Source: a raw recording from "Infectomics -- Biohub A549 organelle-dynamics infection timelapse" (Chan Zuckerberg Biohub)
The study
The archive films live human lung adenocarcinoma A549 cells carrying fluorescent reporters, with or without flavivirus, on a combined label-free and light-sheet microscope (Mantis), to follow organelles during infection. With this marker it holds 4 uninfected fields (well A3) and 16 Zika virus fields at MOI 5 (well B3).

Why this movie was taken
It is an uninfected control; no virus or vehicle was added. Left: fluorescence, green = TOMM20 (mitochondria), magenta = pAL17 (viral infection reporter). The archive labels the plate G3BP1; TOMM20 is inferred from the plate's name and the signal pattern. From general knowledge, not the record, such sensors sit in the endoplasmic reticulum and move to the nucleus once cut by viral protease. Right: label-free phase of the same field, one plane. 67 frames, 30 min apart, 3 to 36 h after the other wells were infected; 0.227 µm per pixel. Fluorescence is a projection that may miss part of the cells' depth, with gamma 0.7 and fixed contrast; bright parts can saturate. Bleaching, drift and focus are uncorrected. Fields of a well may overlap. The recording was not chosen for any event.

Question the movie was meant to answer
Without virus, how do the cells, their mitochondria and the reporter signal look and behave over this period?

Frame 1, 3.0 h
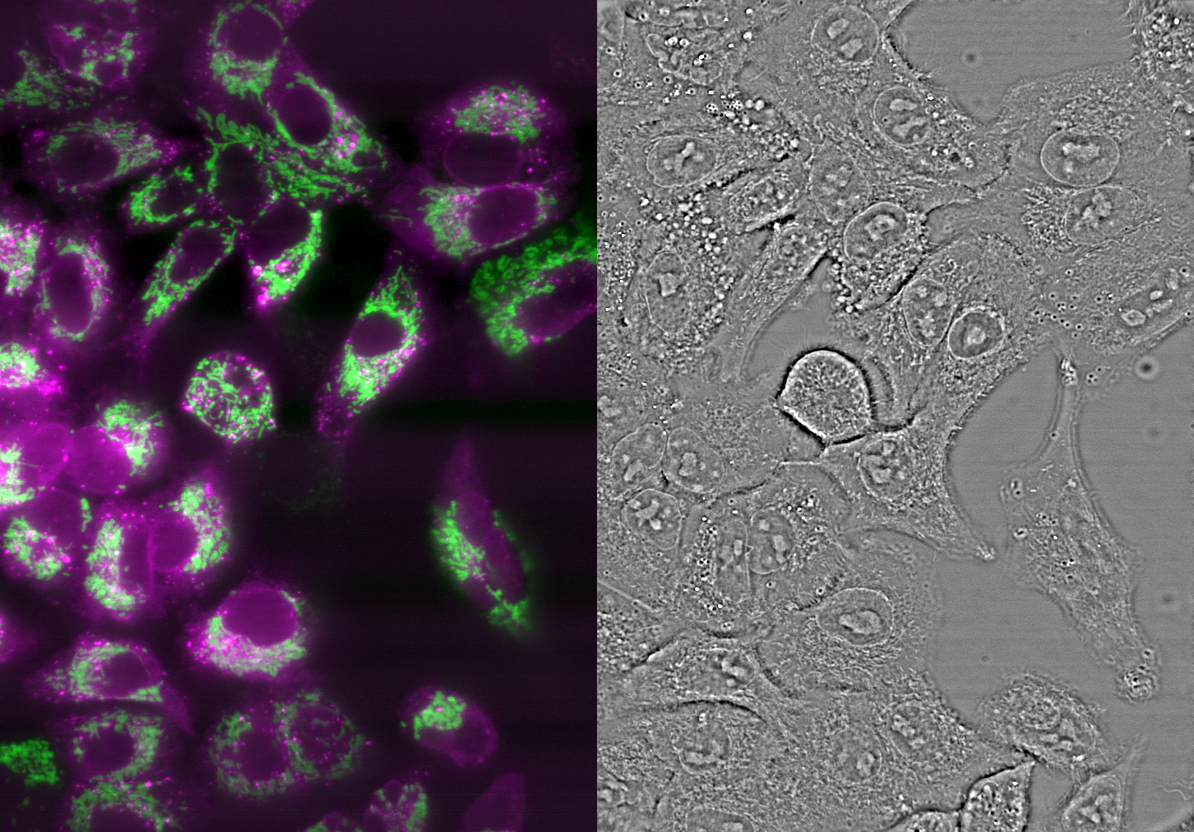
These are A549 cells, a lung adenocarcinoma line derived from alveolar type II-like epithelium, growing as a flat, incomplete monolayer. TOMM20, a receptor of the outer-membrane import machinery, outlines mitochondria that are normally moved along microtubules and remodelled by fusion and fission. The reporter presumably waits at the ER until viral protease releases it to the nucleus; with no virus here, the movie tests how much its signal, the mitochondria and cell behaviour vary on their own.

At 3 h most cells look healthy and in interphase: they are spread, with smooth nuclear outlines and prominent nucleoli in phase, and mitochondria form filaments and dense clusters beside the nucleus. Some cells near the crowded side hold many refractile granules, probably lipid droplets or other vesicles. One cell has rounded up, with mitochondria scattered through its body and no clear nucleus, which suggests mitosis, although detachment is possible.

The reporter is already uneven, appearing as cytoplasmic puncta and a diffuse haze that also overlies several nuclei. Nuclear signal therefore cannot by itself mean infection; leaky localisation, some free fluorophore, or ER above and below the nucleus in the projection could explain it. The spread cell touching the rounded one is almost dark in both channels, so expression differs between cells.

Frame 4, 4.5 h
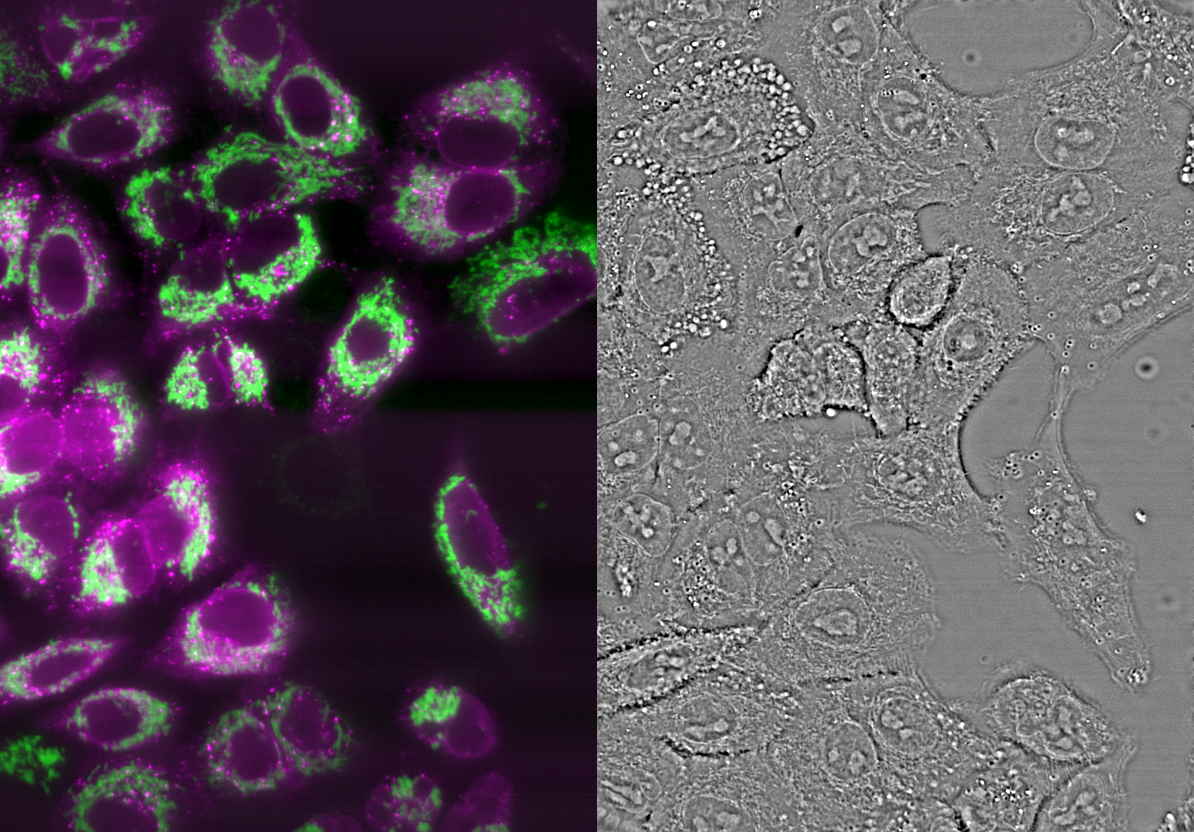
The rounded cell completes mitosis, which settles the earlier doubt about detachment. By 3.5 h it is a tight sphere, with its mitochondria as short pieces around a clear centre that probably holds spindle and chromosomes. In other cells, CDK1-driven Drp1 fission and release from microtubules produce this state and help share mitochondria between daughters. Two daughters are present at 4.0 h. By 4.5 h they are flattening again, each with dense mitochondria on its far side and a faint reporter-lined oval facing its sister, probably the re-forming nucleus with its ER membrane.

A neighbour almost without label had a nucleus with nucleoli at 3 h, contracts by 3.5 h, is two blebbing lobes at 4 h and then two bodies, one still rounded. This is probably a second division, though death or cell overlap cannot be excluded.

Elsewhere, interphase mitochondria gather around nuclei in some cells, while reporter puncta show no consistent shift into nuclei.

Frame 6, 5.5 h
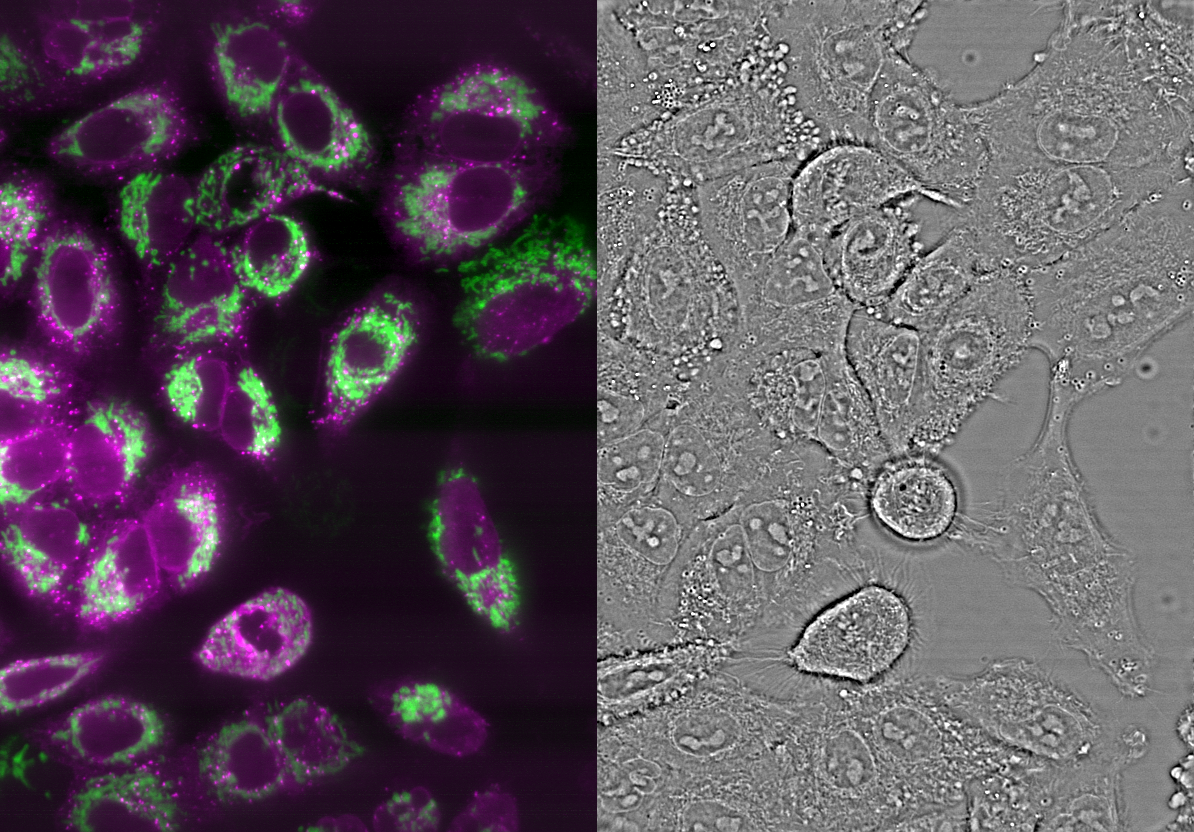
Two more cells enter mitosis. The nearly unlabelled cell at the edge of the gap pulls in its margins by 5.0 h and is a sphere by 5.5 h, held by thin retraction fibres that mark its former footprint. The reporter-bright cell below it keeps an intact nucleus at 5.0 h, then rounds within 30 min: its mitochondria spread as short pieces throughout the cell, and the smooth, hazy nucleus gives way to an irregular dark centre ringed by reporter. This probably reflects nuclear envelope breakdown, with chromosomes and spindle excluding reporter-bearing membrane, so nuclear reporter signal can change with the cell cycle, without virus.

Both bodies from the unlabelled neighbour are now flat with visible nuclei, which strongly supports division over death. The labelled daughters also spread, their nuclei enlarging while mitochondria stay on the outer sides.

Two labelled cells above them contract, one leaving a thin tail; this could be migration or early rounding.

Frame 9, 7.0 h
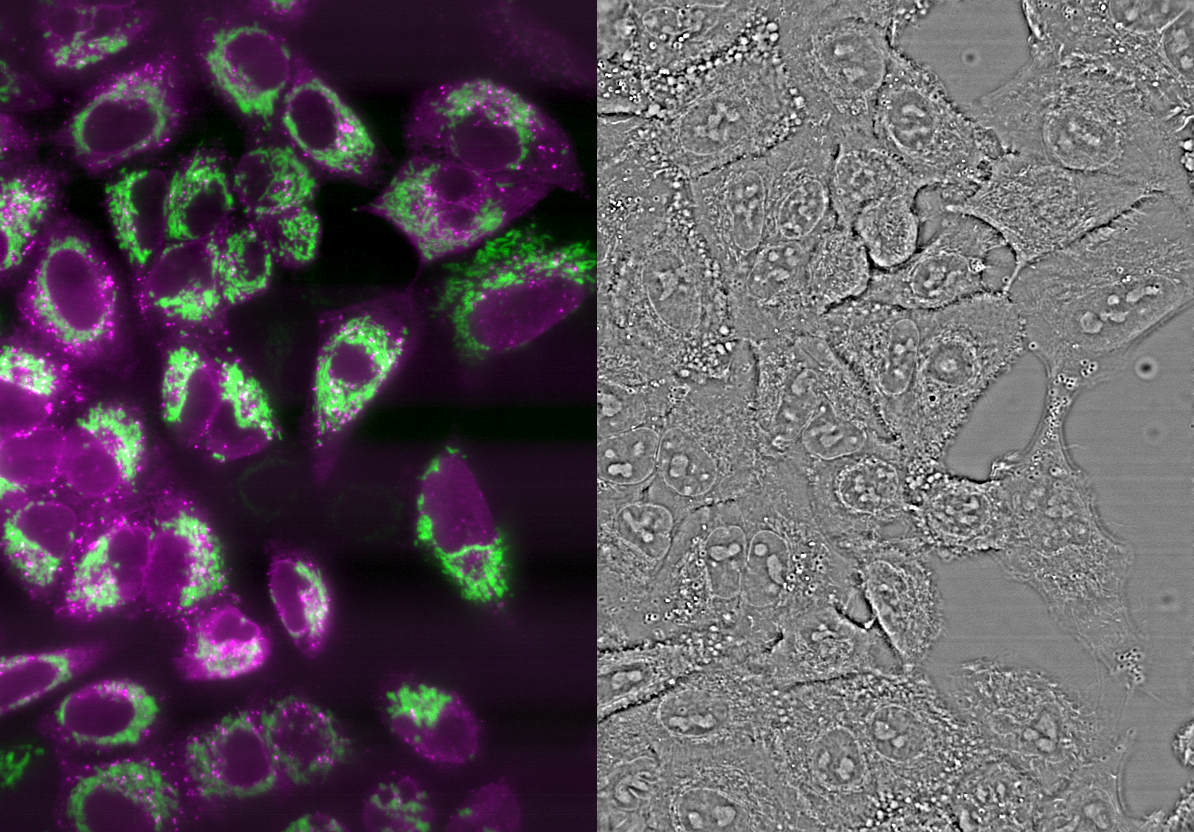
Both cells that rounded up by 5.5 h divide, each giving two daughters by 6.0 h. The nearly unlabelled pair starts as neat spheres and flattens around nuclei with nucleoli by 7.0 h. The reporter-bright pair is ragged and blebbing at 6.0 h, probably because actomyosin pressure pushes membrane out where the cortex is weak. At 6.5 h a thin link, probably an intercellular bridge, still joins the smoother daughters. Reporter covers the centre of one, but by 7.0 h it lies mostly beside a clearer nucleus. Its ER was probably stacked over the nucleus and then spread, so bright central signal can be transient without virus.

The lower contracted cell above them was entering mitosis: it is a sphere with a mitochondria-free centre at 6.5 h and two bodies by 7.0 h. Its upper neighbour probably divided too, since two mitochondria-rich cells replace it by 6.0 h, but no spherical stage was caught and overlapping cells separating remains possible.

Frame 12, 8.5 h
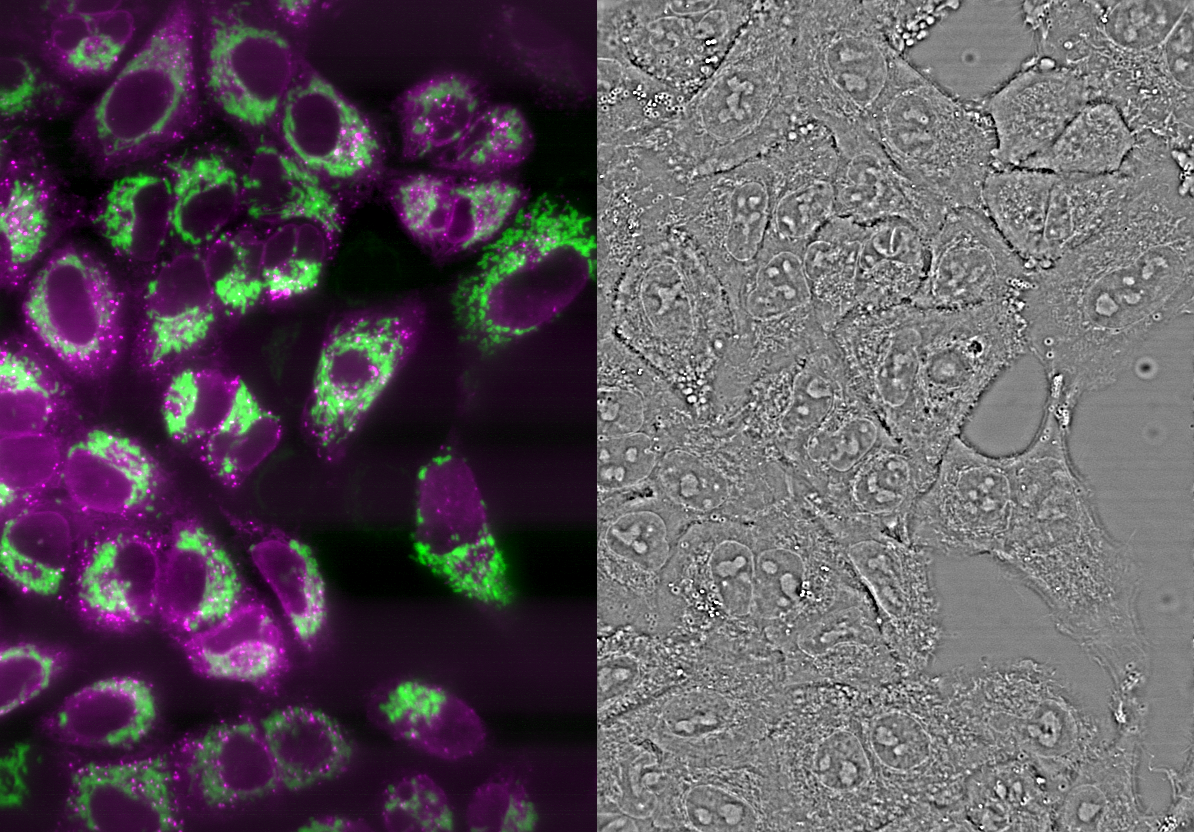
Two neighbouring labelled cells at the crowded edge of the gap pass through mitosis about 30 min apart. The lower is spread at 7.0 h, a sphere at 7.5 h and two daughters by 8.0 h. The upper, contracted at 7.5 h, is a sphere at 8.0 h, with a central band in phase that is probably the metaphase plate, and has divided by 8.5 h. In both spheres, short mitochondria and reporter surround a dark centre, supporting exclusion of membrane by spindle and chromosomes. Their closeness in time might mean they are sisters, but chance is possible.

The pair formed by 7.0 h shows the recovery: mitochondria scattered around each daughter gather into a dense cap on one side as clear nuclei enlarge, probably through renewed microtubule transport toward the centrosome. The reporter-bright daughters continue to spread. In interphase cells the reporter's puncta and nuclear haze show no sustained shift, so division remains the main source of rapid change here.

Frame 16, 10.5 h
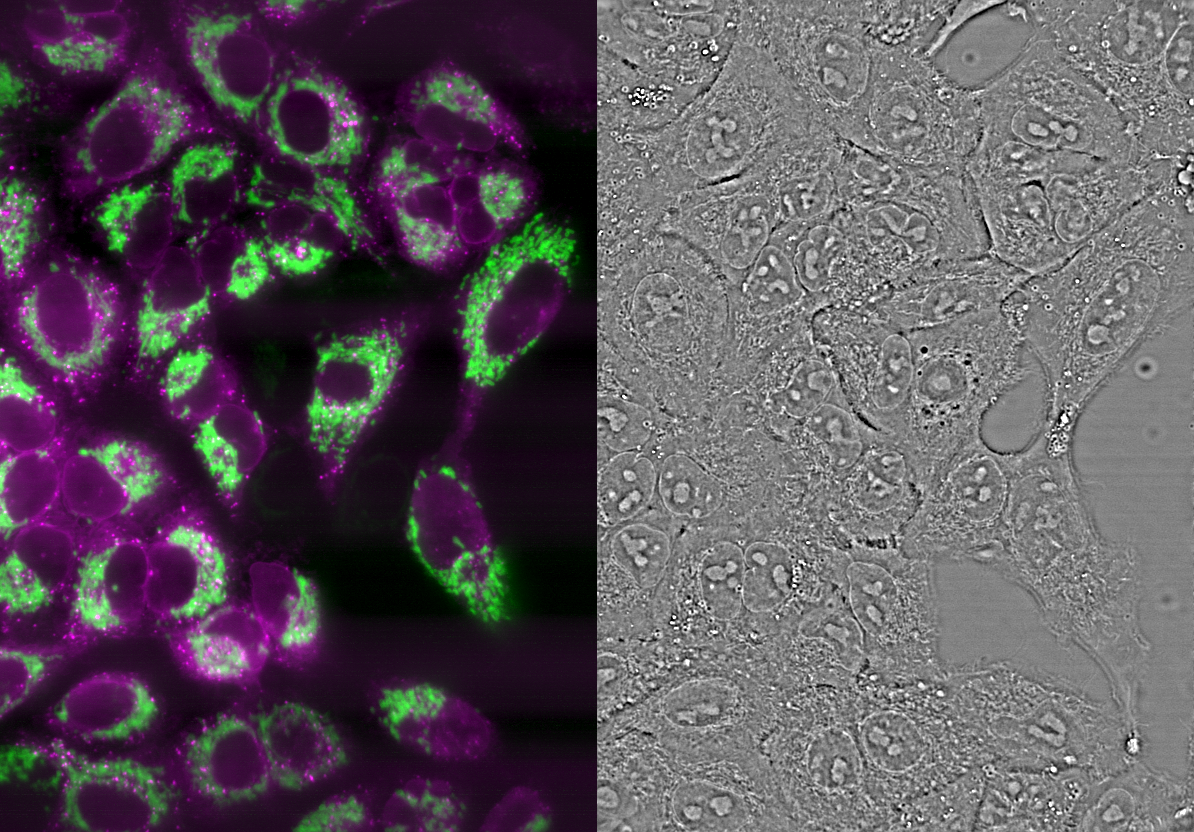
No cell in view clearly rounds up for division in these two hours, so the field turns from dividing to recovering. The daughters of the two neighbouring divisions spread, their nuclei enlarge and nucleoli become visible in phase, probably as ribosomal RNA synthesis resumes. Their scattered mitochondria gather beside the nuclei by 9.5–10.5 h, as in the earlier pair. Thin reporter lines now trace several daughter nuclei, supporting ER-linked membrane continuous with the nuclear envelope.

Interphase mitochondria also move without division. In a pair of cells in the crowd, dense clusters change position around the nuclei as the cells shift past each other, while clusters in cells above them merge and separate in projection.

Cells bordering the small gap advance and narrow it, probably by lamellipodial spreading. The large mitochondria-rich cell beside it elongates, sending mitochondria toward the strand reaching the cell below. That lower cell keeps its nuclear reporter haze, showing that such signal can persist for hours without virus.

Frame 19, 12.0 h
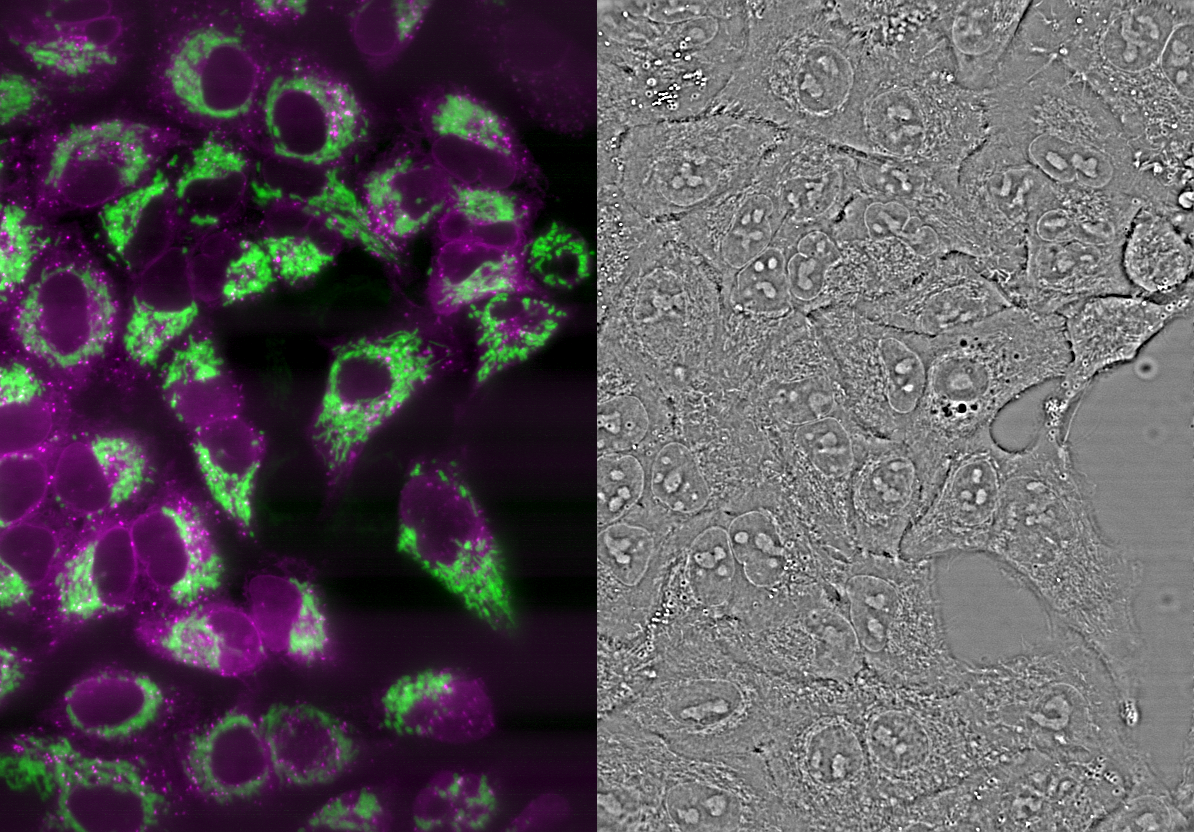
The large mitochondria-rich cell at the edge of the open gap completes mitosis, ending the lull in division. At 11.0 h it is still spread, with a hazy nucleus and mitochondria distributed around it. By 11.5 h it is a sphere with short mitochondria around a dark centre, trailing retraction fibres toward the strand, and by 12.0 h it has become two daughters. One stays compact while the other already spreads along the gap, probably using the old adhesive footprint. Its earlier elongation was therefore not simply migration, and the mitochondrial spread at 11.0 h may have been early preparation for division.

Neighbours also advance: cells close the small gap at the crowded edge by 12.0 h, whereas the one beside the strand stays open. The interphase cell next to that strand extends longer mitochondrial filaments outward, while round vesicles, up to about 2 µm wide, gather beside its nucleus. They are dark where nucleoli and dense granules are bright, so they are probably watery vacuoles such as swollen endosomes or macropinosomes; lipid droplets are denser than cytoplasm (PMC6027917) and should look bright, unless defocus reverses the contrast. Reporter haze and nuclear outlines persist in other cells without a sustained nuclear shift.

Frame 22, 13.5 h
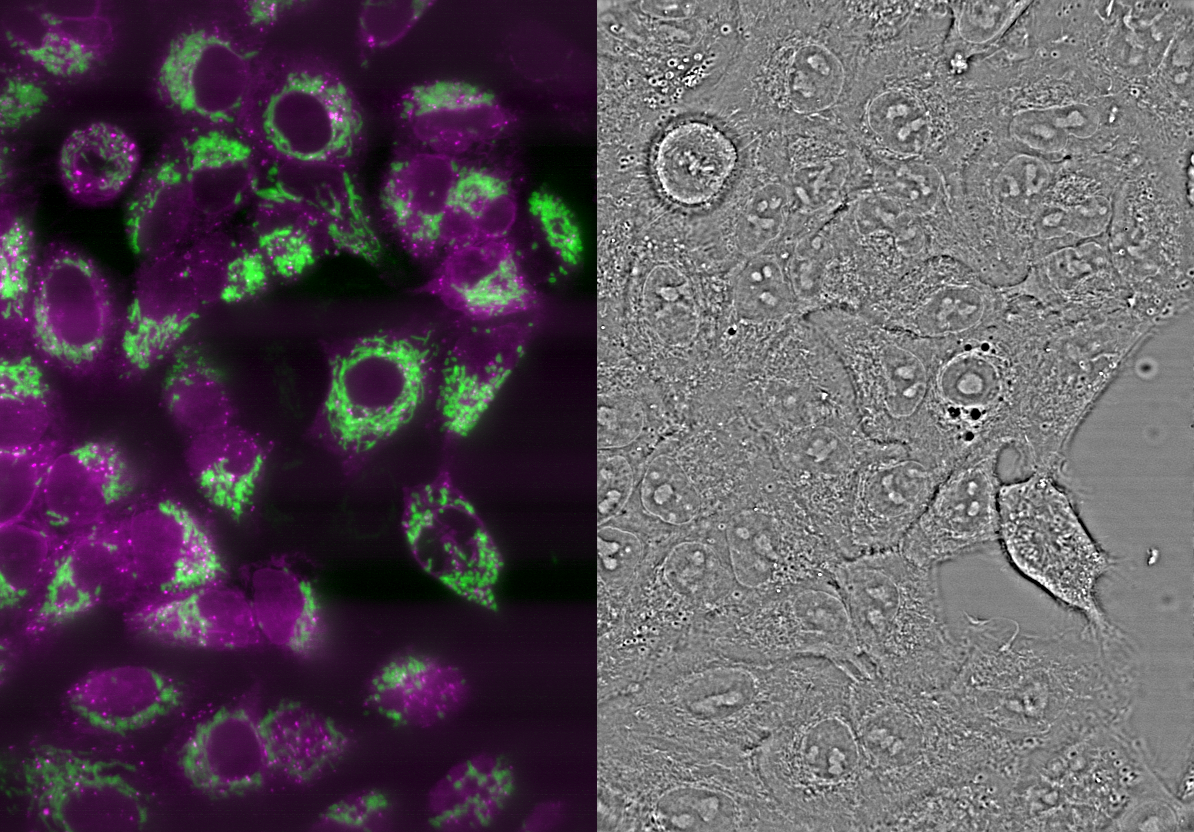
Two more labelled cells enter or approach mitosis. The large cell on the crowded side still has a nucleus while its margins tighten at 13.0 h. By 13.5 h it is a sphere, with mitochondria and reporter puncta surrounding a clear centre where phase shows what are probably condensed chromosomes. The cell bordering the open gap changes more gradually: its mitochondria line more of the nucleus from 12.5 h. By 13.5 h it has contracted, its mitochondria have spread into short pieces, and an irregular dark centre replaces the hazy nucleus, probably at nuclear envelope breakdown.

The daughters present at 12.0 h recover. The compact one flattens, while its sister spreads along the gap and its mitochondria regather. The opening beside the strand shrinks to a slit as cells spread.

The vesicle-bearing interphase cell reverses its earlier extension, drawing mitochondria into a ring around its nucleus. This might precede mitosis, but is also ordinary remodelling. Nuclear rims fade together in several neighbours, probably from focus rather than reporter release.

